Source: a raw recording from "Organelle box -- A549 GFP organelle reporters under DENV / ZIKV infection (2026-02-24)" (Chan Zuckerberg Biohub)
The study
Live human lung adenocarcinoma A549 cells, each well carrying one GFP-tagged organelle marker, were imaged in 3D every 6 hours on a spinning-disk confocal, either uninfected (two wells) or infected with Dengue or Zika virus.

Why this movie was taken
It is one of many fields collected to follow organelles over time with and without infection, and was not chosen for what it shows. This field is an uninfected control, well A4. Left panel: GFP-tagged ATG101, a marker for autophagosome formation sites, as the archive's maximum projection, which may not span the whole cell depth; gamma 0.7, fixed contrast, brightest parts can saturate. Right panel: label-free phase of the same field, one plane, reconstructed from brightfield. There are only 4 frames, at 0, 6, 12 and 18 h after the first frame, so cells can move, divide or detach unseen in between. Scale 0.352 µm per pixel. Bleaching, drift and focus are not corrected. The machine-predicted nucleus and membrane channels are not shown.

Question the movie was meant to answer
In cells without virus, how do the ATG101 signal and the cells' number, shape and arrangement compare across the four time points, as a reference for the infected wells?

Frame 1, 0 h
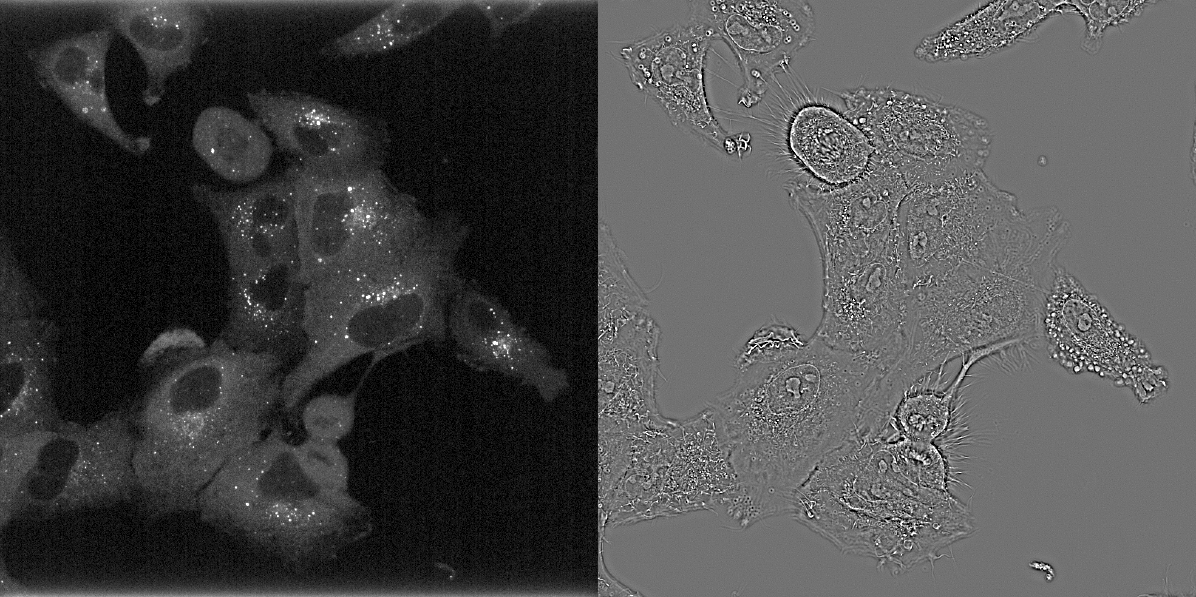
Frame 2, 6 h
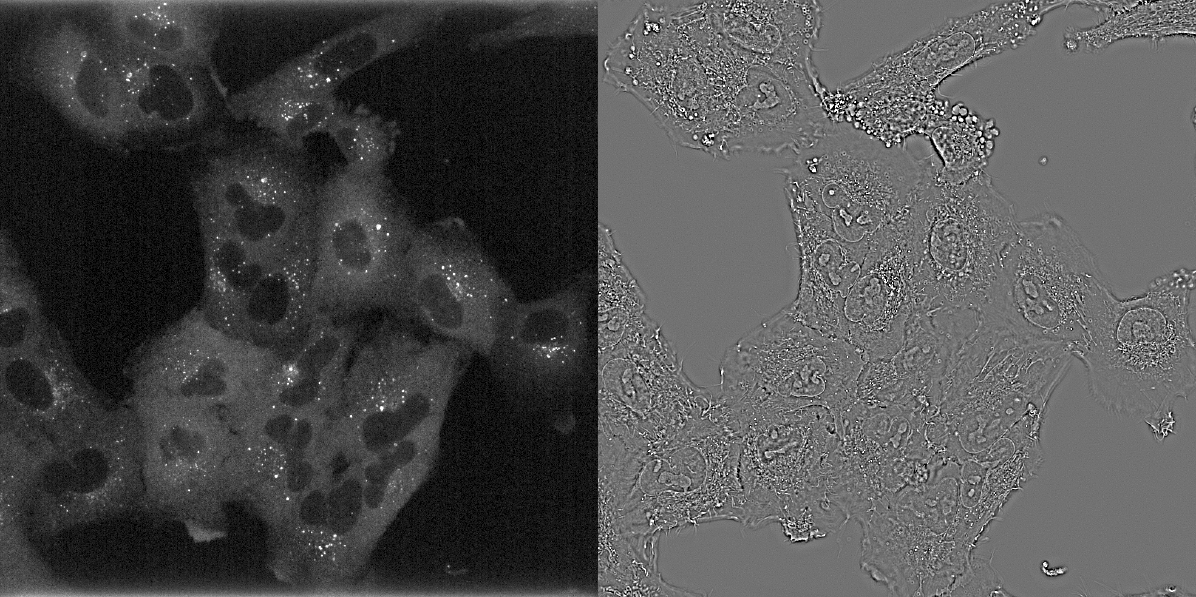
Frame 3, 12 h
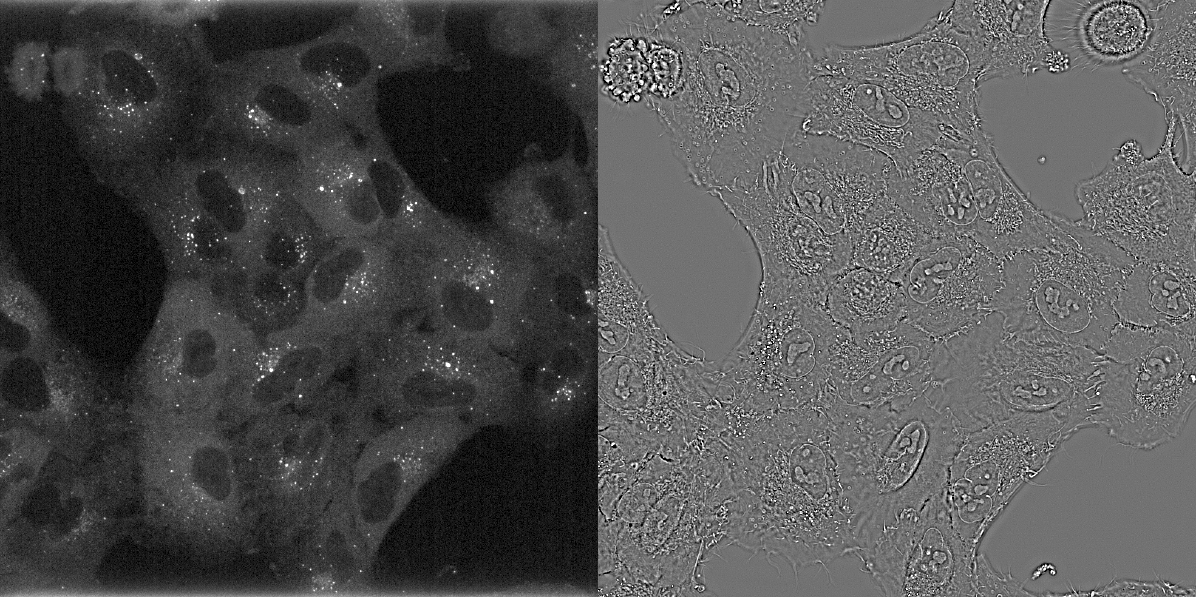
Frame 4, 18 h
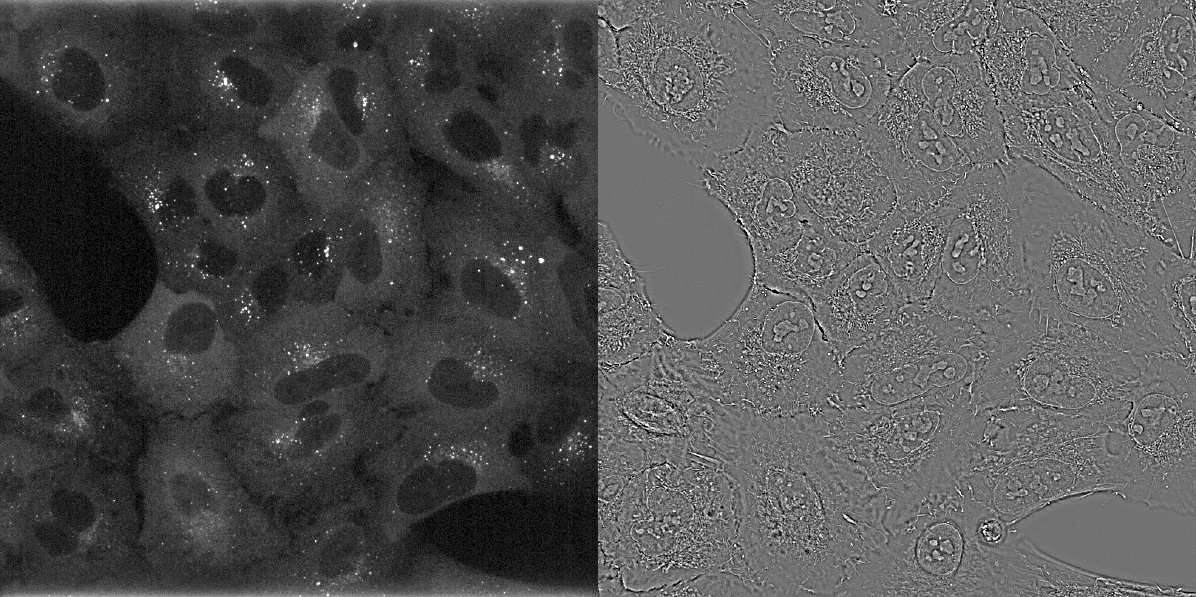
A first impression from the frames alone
About ten nuclear profiles share only about four ATG101 clusters at 6 h, moving toward one cluster per nucleus by 12 h. At 6 h the filled bay holds roughly ten small, lobed or paired nuclear profiles in cytoplasm with no clear borders, but only about four juxtanuclear ATG101 clusters. By 12 h the same area has fewer, larger, mostly separate nuclei, most with one cluster beside them. If each cell organises one cluster, as puncta gathered near a centrosome would, the 6 h mismatch suggests two or more profiles per cell. These could be binucleate cells, multilobed nuclei after faulty mitosis, or lobes that later round up. Overlapping cells, daughters that have not yet rebuilt a cluster, and exchange of cells in the unseen interval are alternatives. Counts are by eye.

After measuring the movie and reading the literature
Ten "nuclei" are mostly lobes of five nuclei
At 6 h the ten or so dark nuclear shapes in the filled gap are best read as lobes of five irregular nuclei with about five clusters of the autophagy marker beside them, so the apparent shortage of clusters largely disappears, although no membrane or DNA label was available to prove it.

One test that would settle this could not be run: whether each nucleus has its own cell. That needs membrane and DNA channels or the z-stack, which are not shown. What follows concerns whether the dark profiles at 6 h are separate nuclei.

The first reader saw about ten nuclear profiles and four ATG101 clusters in cells that had filled a gap by 6 h, with one cluster per nucleus by 12 h. The profiles are there. At the strictest useful threshold they form nine bodies, but they join as it is relaxed: of 12 settings, five give five bodies, three give six, two give four and two give nine. The necks explain this. On a scale where 0 is nuclear lobe and 1 is cytoplasm, 7 of 7 necks inside the proposed nuclei lie at 0.04-0.21. All four paths between the proposed nuclei lie at 0.38-0.78, and 7 of 7 separate-looking neighbours elsewhere lie at 0.30-0.95. Against this, a synthetic gap of one pixel would read 0.10-0.23, so two touching nuclei are not excluded for the lowest body and the three-lobed one on the left. The grouping was also chosen by eye first.

A maximum projection fills dark regions with any bright cytoplasm above or below. It can therefore make a lobed nucleus look like several, and is less able to create a false neck; blur can do the latter. Projection may thus have helped produce the original count, and may also merge clusters from different depths.

Puncta density finds five clusters in the bay at moderate cut-offs, four or three at stricter ones. Five lobed nuclei with five clusters is the best reading, about 70 % likely, and leaves little mismatch. At 12 h the box holds four to five clusters, so no shift towards one per nucleus is shown. At 18 h it falls to two at moderate cut-offs, so the pairing is not steady.

Nuclei here become smoother from 6 to 12 h (median solidity 0.839 to 0.887), but two of three other uninfected movies go the opposite way, and 13 of 26 main-movie nuclei scored are still lobed at 18 h. Lobed nuclei were seen by eye in all five other movies. Why they are lobed is untested. A possible notch-facing position of the cluster held for 4 of 5 bay nuclei but only 34 of 66 across uninfected movies, about 28 expected.

The record has no paper. The nearest work opened is PMC13672370, on microtubule-deformed nuclei after mitotic slippage; compact juxtanuclear Golgi is ordinary in G1 (PMC7290758). Little is left as new beyond a caution: in this bay, counting dark GFP profiles overestimates nuclei.

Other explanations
1) Binucleate cells with touching nuclei: not excluded for E (neck 0.19) and B (0.21, 0.19). Would keep part of the first reader's idea for 1-2 of 5 bodies, giving 6-7 nuclei to 5 clusters. About 20 %. Separate bodies that seem to share a cell do occur elsewhere (uninfected2_1, frame 1: three bodies, necks 0.45 and 0.30). 2) Overlapping cells in the projection: phase outlines of C and D cross but each has a cluster. About 5 %. 3) Faulty mitosis or post-mitotic lobes that later round up: the dividing pair at 0 h could supply two of the five at most; field-wide rounding repeated in 1 of 3 other uninfected movies; cells cannot be followed. As the cause of all lobes about 5 %; for some, cannot tell. 4) Cells lacking a cluster: none of five at cut-offs 2.5-3.5, but one or two at 4.0-5.0. 5) Focus or bleaching: outlines are visible in both channels; unlikely, not measured.

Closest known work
PMC13672370 (opened, passages), the nearest: tetraploid RPE-1, BJ and HCT116 cells made by mitotic slippage have deformed nuclei with low solidity caused by microtubules, and megakaryocytes have one multilobulated nucleus. Same: single lobed nuclei scored by solidity. Different: induced polyploidy, other cells, no ATG101; ploidy and microtubules unknown here. Left as new: only an unproven pairing of ATG101 clusters with lobed A549 nuclei. PMC7290758 (opened, passages): Golgi is compact at the centrosome in G1, spread in S/G2. Same: one juxtanuclear focus. Different: Golgi, not ATG101. PMC4691241 and PMC5526835 (not opened): GABARAP at the centrosome feeds autophagosome formation. Same: centrosome-autophagy link. Different: another factor, no counts per nucleus.

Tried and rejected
Claim that necks are darker than any 0.35 µm gap: withdrawn after normalising and varying blur. Cluster-in-notch test: 42 % within 60 degrees with ragged outlines, weak excess with cleaner ones. General rounding from 6 to 12 h: opposite in 2 of 3 other uninfected movies. Steady one cluster per nucleus to 18 h: not supported in the bay box, where clusters drop to 2 at cut-offs 3.0-4.0. Falling solidity in ZIKV_5 (0.878 to 0.764): not pursued, one field, crowding and poor outlines. A check printed no counts. Tracking the dividing pair: impossible with 6 h gaps.

